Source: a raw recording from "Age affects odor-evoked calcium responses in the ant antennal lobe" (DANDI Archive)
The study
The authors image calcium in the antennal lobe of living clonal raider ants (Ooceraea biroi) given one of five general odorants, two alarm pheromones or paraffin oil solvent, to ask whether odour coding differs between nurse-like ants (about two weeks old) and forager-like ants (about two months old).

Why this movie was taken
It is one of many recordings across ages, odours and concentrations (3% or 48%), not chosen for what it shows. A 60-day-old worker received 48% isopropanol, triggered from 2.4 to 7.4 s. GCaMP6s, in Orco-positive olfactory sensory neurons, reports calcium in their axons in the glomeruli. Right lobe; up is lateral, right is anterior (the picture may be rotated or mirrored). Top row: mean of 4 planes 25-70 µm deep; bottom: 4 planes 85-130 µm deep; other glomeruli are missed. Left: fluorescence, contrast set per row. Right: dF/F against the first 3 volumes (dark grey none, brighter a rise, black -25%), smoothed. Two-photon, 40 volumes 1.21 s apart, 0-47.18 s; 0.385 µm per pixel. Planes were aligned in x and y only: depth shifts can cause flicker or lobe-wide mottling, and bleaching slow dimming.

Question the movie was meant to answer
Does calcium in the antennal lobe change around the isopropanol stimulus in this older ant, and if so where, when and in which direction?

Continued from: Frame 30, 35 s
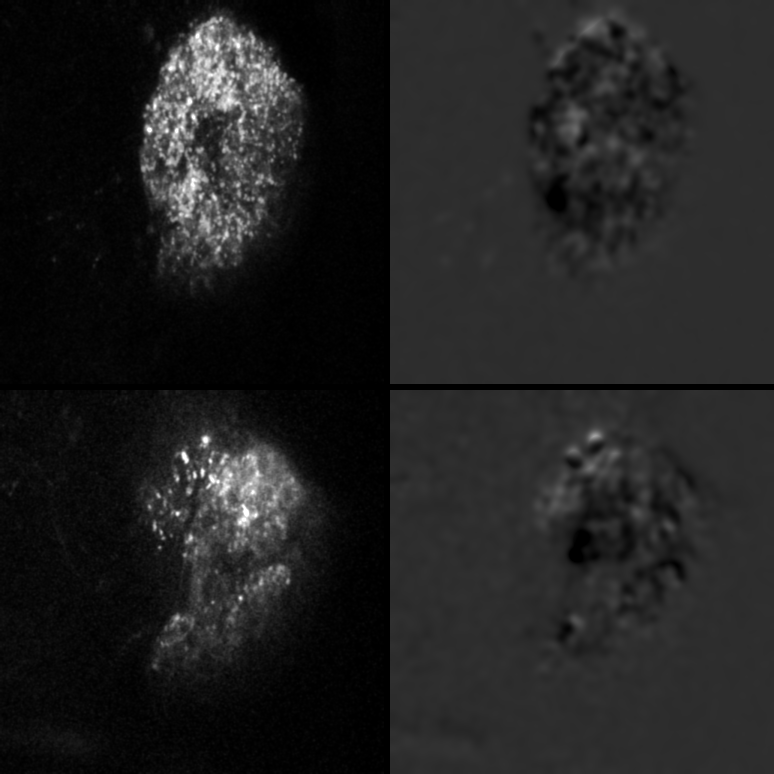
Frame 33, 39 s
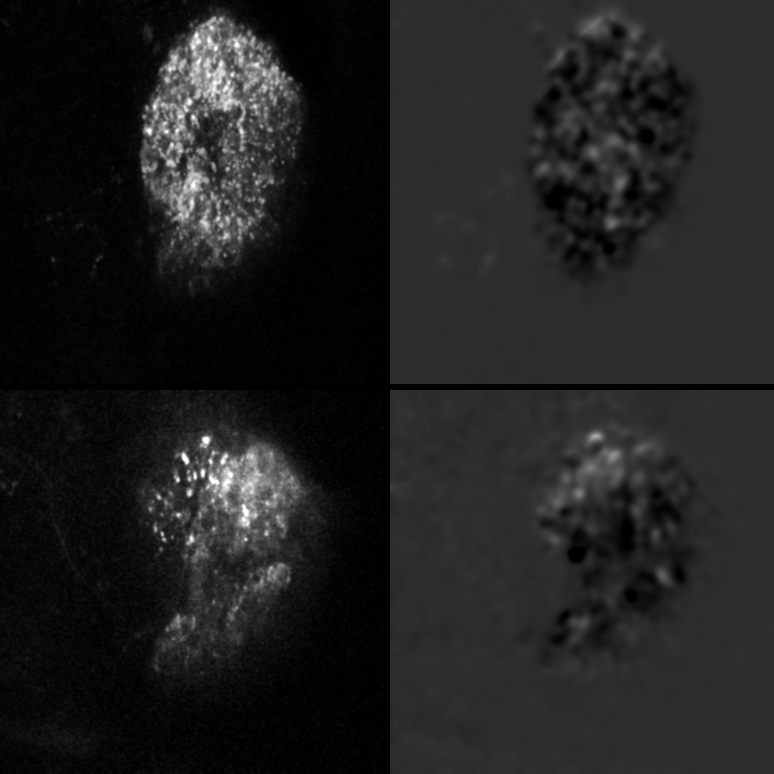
The brain drifts into another displaced posture over about 3 s, reaching it some 32 s after odour offset by the trigger, and no sampled glomerulus shows a convincing calcium rise. At 36 s the shallow terminals are still fairly calm and a few deep posterior-lateral axon bundles dip. From 38 s those bundles rise above baseline while shallow gains and losses coarsen, covering the neuropil by 39 s, and its medial end falls from slightly raised to reduced. This resembles the gradual shift at 23 s. The ring-like glomerular rim at the deep medial end blurs and fine processes sharpen outside the lobe, so different tissue has probably entered the planes; late odour-driven firing is less likely.

The shallow posterior-medial loss, compact through 36 s, fragments and blends with equally dark neighbours by 39 s. A displaced patch of terminals could do that, so lasting suppression of one glomerulus's axons becomes less convincing, though motion could also mask it. The deep posterior loss shrinks but persists.

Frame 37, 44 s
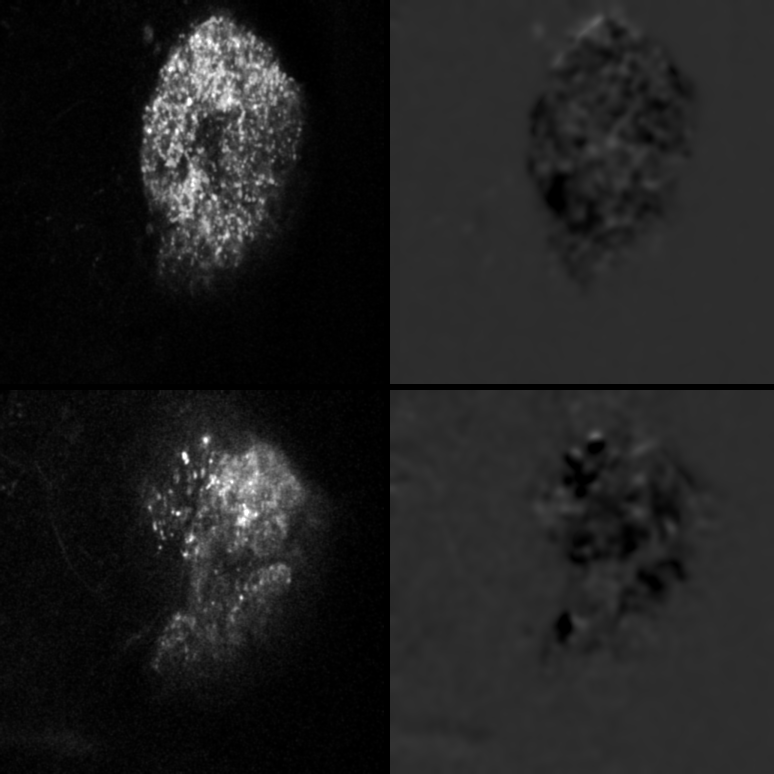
The brain holds its displaced posture until 42 s, then jumps to another within one volume, about 36 s after odour offset by the trigger; no glomerulus shows a convincing calcium rise. The deep posterior-lateral axon bundles stay above baseline through 42 s, then several fall well below it by 44 s as the pattern of bundle profiles changes. Shallow mottling eases at 41 s, returns at 42 s and mostly clears at 44 s. Such abrupt changes across many bundles and terminals suit movement better than coordinated changes in firing.

The shallow posterior-medial loss is compact again at 44 s, so motion probably masked it at 39 s. Lasting suppression of one glomerulus's axons therefore remains possible, but the loss may simply mark terminals still away from their baseline position. The deep losses argue for caution. The once-compact posterior one nearly fills in at 42 s and returns as a broader patch at 44 s, and the loss at the posterior side of the deep medial compartment, which has come and gone since 5 s, deepens again, as shifting anatomy could produce.

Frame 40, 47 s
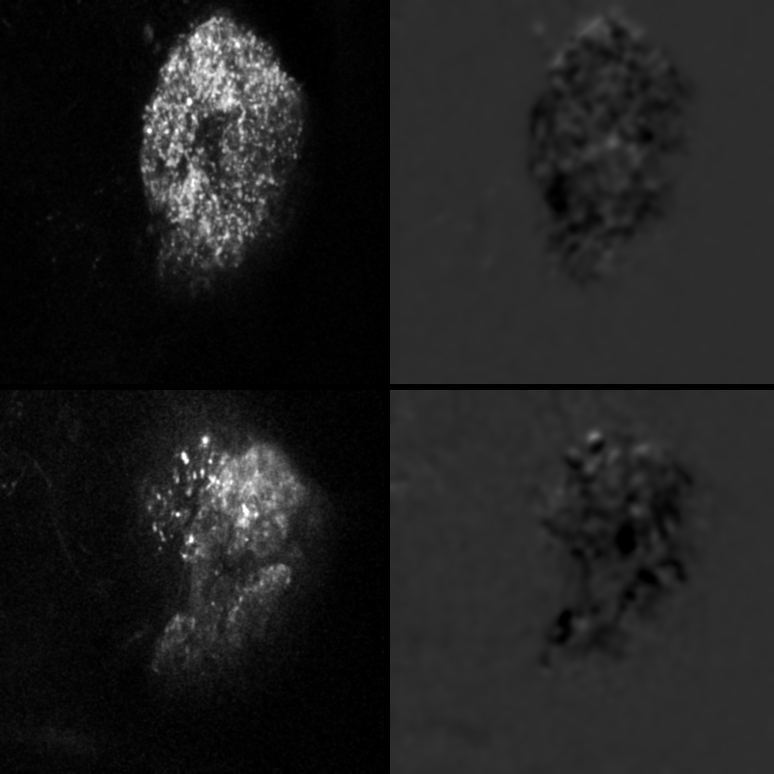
The brain shifts once more and partly returns, and the recording ends about 40 s after odour offset by the trigger with no glomerulus clearly raised. At 45 s the deep posterior-lateral axon bundles and the anterior-medial compartment darken together; by 46 s both recover substantially, and by 47 s bright edges flank the bundles' remaining losses. Such joint changes again suit displacement better than firing. The shallow terminals end about 6% below their starting brightness on average, a drift slow enough to be bleaching.

The shallow posterior-medial loss persists near 16% but spreads at 45 s and is less uniform by 47 s. Lasting suppression of one glomerulus's axons is not excluded, but the deep medial loss persists too, beside a small gain, as displaced terminals would produce. A compact loss within the deep lobe is strong again at 46 to 47 s; it has come and gone with the tissue's posture since about 19 s, so it need not reflect odour-driven suppression.

So the only candidate excitation by isopropanol in this trial is the modest rise of shallow posterior-lateral terminals from 6 to 18 s, partly confounded by motion. Weak, masked or unsampled responses remain possible; one ant cannot test an age effect.

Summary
Odour opens receptor/Orco channels in olfactory sensory neurons of the ant's antenna. In insects generally, their axons converge by receptor type on glomeruli, so an odour becomes a spatial pattern of calcium entry. GCaMP6s reports this input here. The lobe rested at 0 s. By trigger, isopropanol came from 2.4 to 7.4 s. From 5 s the brain moved, probably in depth: deep axon bundles lost signal and shallow terminals became mottled. Amid this, a patch about 20 µm across in the shallow posterior-lateral lobe rose by nearly 20% at 6 s, peaked near 24% at 8 s, stayed at about 15% until 18 s and reached baseline by 22 s. The tissue partly returned at 11 s, left again at 12 s, came close to rest at 19 s, drifted away by 23 s, snapped back at 24 s, and kept shifting until 47 s. Anatomy in the planes changed with most shifts, favouring displacement over coordinated firing. A compact loss at the shallow posterior-medial edge built gradually from about 10 s, stood out by 19 s, reached about 20% near 29 s and lasted to the end.

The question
The movie answers this partly. Most changes were mixed gains and losses along edges and axon bundles, as displacement would produce. The best candidate for an isopropanol response is the shallow posterior-lateral rise. It began within about 4 s of the trigger, persisted in the calmer view at 11 s, and was absent at 29 s when the lobe had almost the same arrangement. In this ant's other isopropanol trial the deep bundles brightened instead of dimming, yet the corresponding shallow region rose by about 20%; two other older ants showed rises of about 15% in a similar place. Propionic acid gave no such early rise there in this ant, but raised one deep glomerulus by more than 100%, so its axons could report strong responses. The rise sharpened with displacement, so its size is uncertain. Suppression at the posterior-medial loss is less secure. Brief, weak, motion-masked or unsampled responses remain possible. One trial without a solvent or young-ant comparison says nothing about age.

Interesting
1. The shallow posterior-lateral rise may be a weak, slowly decaying response of one or a few glomeruli to isopropanol. Confidence is moderate, because movement brightens the same patch. Repeated isopropanol and paraffin oil trials, with depth-corrected volumes and a calcium-insensitive fluorophore in the same axons, would separate them.

2. The shallow posterior-medial loss could reflect lasting inhibition of a tonically active receptor's axons. It deepened between matching views at 11 and 29 s, which displacement explains poorly, but the same ant's other isopropanol trial did not show it. Confidence is low. Solvent trials and longer baselines would show whether it follows odour or drifts spontaneously.

3. The brain revisited similar postures without odour: 29 s resembled 11 s, and 39 s resembled 23 s. Muscle contraction or haemolymph pumping could do this. I am fairly confident of movement but not of its cause. Filming the antennae, mouthparts and abdomen during fast volumetric imaging, including no-odour trials, would test it.

